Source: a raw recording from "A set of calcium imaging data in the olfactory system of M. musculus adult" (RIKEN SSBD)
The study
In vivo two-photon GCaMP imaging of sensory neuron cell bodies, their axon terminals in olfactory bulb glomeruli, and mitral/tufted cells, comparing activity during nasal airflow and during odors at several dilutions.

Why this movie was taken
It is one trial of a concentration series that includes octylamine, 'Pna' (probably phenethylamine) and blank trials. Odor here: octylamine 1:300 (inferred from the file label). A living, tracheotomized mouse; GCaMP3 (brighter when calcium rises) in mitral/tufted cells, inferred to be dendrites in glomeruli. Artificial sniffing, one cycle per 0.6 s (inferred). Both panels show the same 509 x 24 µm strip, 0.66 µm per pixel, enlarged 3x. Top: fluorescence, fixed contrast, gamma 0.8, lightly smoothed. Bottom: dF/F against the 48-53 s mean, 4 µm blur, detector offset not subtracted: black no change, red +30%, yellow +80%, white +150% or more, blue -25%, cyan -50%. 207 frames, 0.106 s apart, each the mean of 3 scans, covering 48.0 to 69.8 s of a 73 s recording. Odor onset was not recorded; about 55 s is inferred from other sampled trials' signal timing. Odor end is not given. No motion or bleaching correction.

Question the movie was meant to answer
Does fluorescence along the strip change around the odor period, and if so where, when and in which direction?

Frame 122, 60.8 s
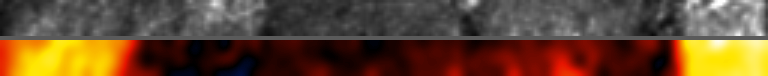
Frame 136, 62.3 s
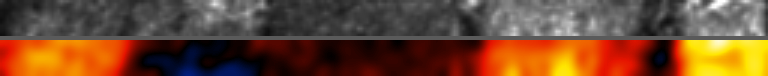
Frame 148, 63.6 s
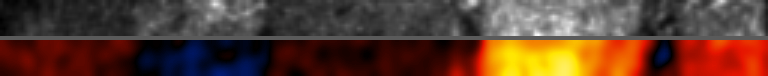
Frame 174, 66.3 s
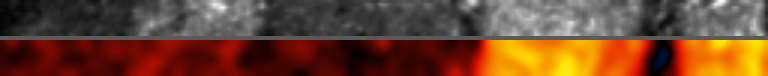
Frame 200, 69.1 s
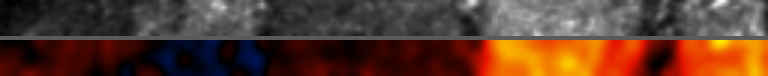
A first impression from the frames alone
The wide tuft moves to nearly opposite sniff phase once active. Seen, as measured in the notes: before odor the tuft lagged the brightest glomerulus by about 0.1 s, but from about 60 s its pulses peak near the other glomeruli's troughs in a 0.6 s cycle, and this persists to the end. Light from neighbors would give pulses in step, so it is not simple blur. Established: mitral and tufted cells can prefer different sniff phases. Inference: the late signal may come from a mitral-dominated or inhibition-gated population, or from odor drive arriving in the other airflow phase. A shift of almost half a cycle within one trial in one glomerulus would be notable.

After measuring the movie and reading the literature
One glomerulus flips its sniff timing after odor
In two octylamine trials in one mouse, one spot in the smell centre was first quieted and later became active, and its small sniff-by-sniff pulses then fell almost between those of its neighbours, which they did not do before odor, in a no-odor trial or in two trials with another odor.

What could not be tested comes first: there is no airflow trace, no static-dye control for axial motion, no change of sniff rate, no cell-type label and only one mouse. Cause and mechanism are therefore open.

In the olfactory bulb each sniff produces a calcium pulse in the mitral/tufted dendrites of a glomerulus even without odor. The first reader reported that the wide tuft changes its pulse timing during octylamine until it peaks in its neighbours' troughs. The timing change is there. In the main movie 0 of 11 sniffs before odor are more than 0.2 s from the brightest glomerulus, against 4 of 4 at 59.8-62.3 s and 11 of 11 from 62.8 s to near the end; half a cycle is 0.30 s. The far glomerulus departs in 0 of 31 sniffs.

Three refinements matter. The tuft's own shift is 100-150 degrees. The old pulse is lost at odor onset, when the glomerulus is suppressed, and the new one slides by about 0.15 s as it grows. And the late modulation is small, about 3% of the signal.

Across trials it appears in 2 of 2 octylamine trials and 0 of 3 others. The 1:2700 repeat is weaker, with 8 of 11 late sniffs beyond 0.2 s and none earlier. Two trials make a case for dependence on octylamine, not a proof.

Detrending bias and light from neighbours are excluded. A brightness-scaled focus artefact is unlikely, because the equally bright tuft in the blank pulses in phase and adjacent tissue shows no such modulation. It is not ruled out: small sniff-locked motion and contrast changes occur elsewhere in the strip. Averaging three scans limits the pulse shape but treats all columns alike.

The far glomerulus is itself near opposition in 31 of 31 blank sniffs and joins its neighbours during Pna. Opposed timing thus belongs to the ordinary range in this bulb, which lowers the novelty.

The best account, by inference, is that octylamine suppresses the airflow-locked output of this glomerulus and the later activity is modulated in another part of the sniff. Late excitation, rhythmic inhibition and unmasking of a second cell population cannot be separated.

The likely source paper, Iwata and colleagues 2017, concerns phase coding of odor identity by its title and could not be opened. The nearest paper opened, PMC7378796, reports an odor-evoked phase advance of about 60 ms in putative mitral cells. What is left as possibly new is a larger, delayed and gradual shift to near opposition in one glomerulus, still present when the excerpt ends. I rate it a new case of a known kind.

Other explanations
(a) Axial motion or absorption that scales with brightness. The opposed modulation is only about 3%, so this deserves weight. Against: the tuft in the blank is equally bright (117-128) but modulated +10% in phase; in the 1:2700 trial at 56.5-59.6 s the tuft is bright (about 58) with its pulse nearly gone, yet shows only 0.5-0.8 where a 3% artefact predicts about 1.7; the structure beside the tuft (x 462-474, level 50) shows 0.17 +/- 0.2 where 1.5 is expected. Not excluded without a static dye, since in-phase haze could cancel part. About 8%.
(b) Detrending bias: excluded by simulation. <1%.
(c) Light spread: would be in phase. <1%.
(d) Reference moves, not the tuft: far and faint stay within 0.06 s of the brightest, though the reference itself drifts about 0.05 s. About 3%.
(e) Silencing of in-phase cells unmasks a pre-existing opposed set. Not excluded, about 40%; a version of the main explanation.
(f) Odor drive in the other airflow phase, in this glomerulus only: untestable here, about 10%.
(g) Carry-over from an earlier trial: octylamine trials start with a +0.06 to +0.09 s lag, blank 0.00. It can explain the baseline, not the within-trial change.

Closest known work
Nearest opened: PMC7378796. Same: odor changes the sniff phase of putative mitral cells, attributed to inhibition at baseline. Differs: a phase ADVANCE of about 60 ms (269 to 207 ms) in excitatory responses by patch recording; tufted timing unchanged. Left as new relative to it: a larger, delayed, gradually sliding shift to near opposition in a whole glomerulus after suppression.
PMC6597857 (opened): sniff-linked suppression in M/T cells, including to clean air; no within-trial reversal in passages read.
PMC8059884 (opened): suppressive and biphasic glutamate signals on M/T dendrites, and says M/T suppression mostly mirrors reduced input, which speaks AGAINST lateral inhibition as the default cause; no opposed phase in passages read.
PMC4672005 (opened): latency changes with concentration and adaptation; no reversal in passages read.
PMC3027679 and PMC3610170 (searched within): nothing matching.
Iwata 2017, Fukunaga 2012, Igarashi 2012, Shusterman 2011: not opened (two attempts at PMC copies failed). Only selected passages were read, so absence in print is weakly established.

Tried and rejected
Baseline-rise bias, light spread, edge motion (gradient terms 0.22 or less per SD against a brightness term of -3.9) were rejected.
Raw-data handling: strip excerpting cannot make opposed timing, as columns share scan lines. Averaging 3 scans blurs all columns equally; 9.4 frames/s resolves 1.67 Hz, but 5-6 points per cycle cannot tell a sharp pulse from a dip. Aliased heartbeat is unlikely, since the late frequency equals the sniff's. Gamma and fixed contrast were undone; the detector offset is unknown, so percentages are approximate. The excerpt ends at 69.8 s, so recovery is unseen.
MEASUREMENTS AGAINST OR AWKWARD: (1) sniff-locked motion is detectable elsewhere in the late main movie: brightest y 0.091 +/- 0.020 px, far y 0.085 +/- 0.037, vessel x 0.118 +/- 0.026 (tuft at most 0.04). (2) Fine contrast is sniff-locked in the brightest glomerulus (2.3 +/- 0.5%), weakly in the tuft (1.0 +/- 0.5%), and up to 7% in the blank's control strip, so axial motion or dendrite-level signal exists. (3) Near-opposition is not unique: the far glomerulus is beyond 0.15 s in 31 of 31 blank cycles and in 18 of 22 pre-odor Pna cycles (weak pulse), then 0 of 10 early in Pna odor. (4) Tuft level in late octylamine 1:2700 is only 95. (5) At 56.5-59.6 s only 3 of 5 main cycles are opposed.

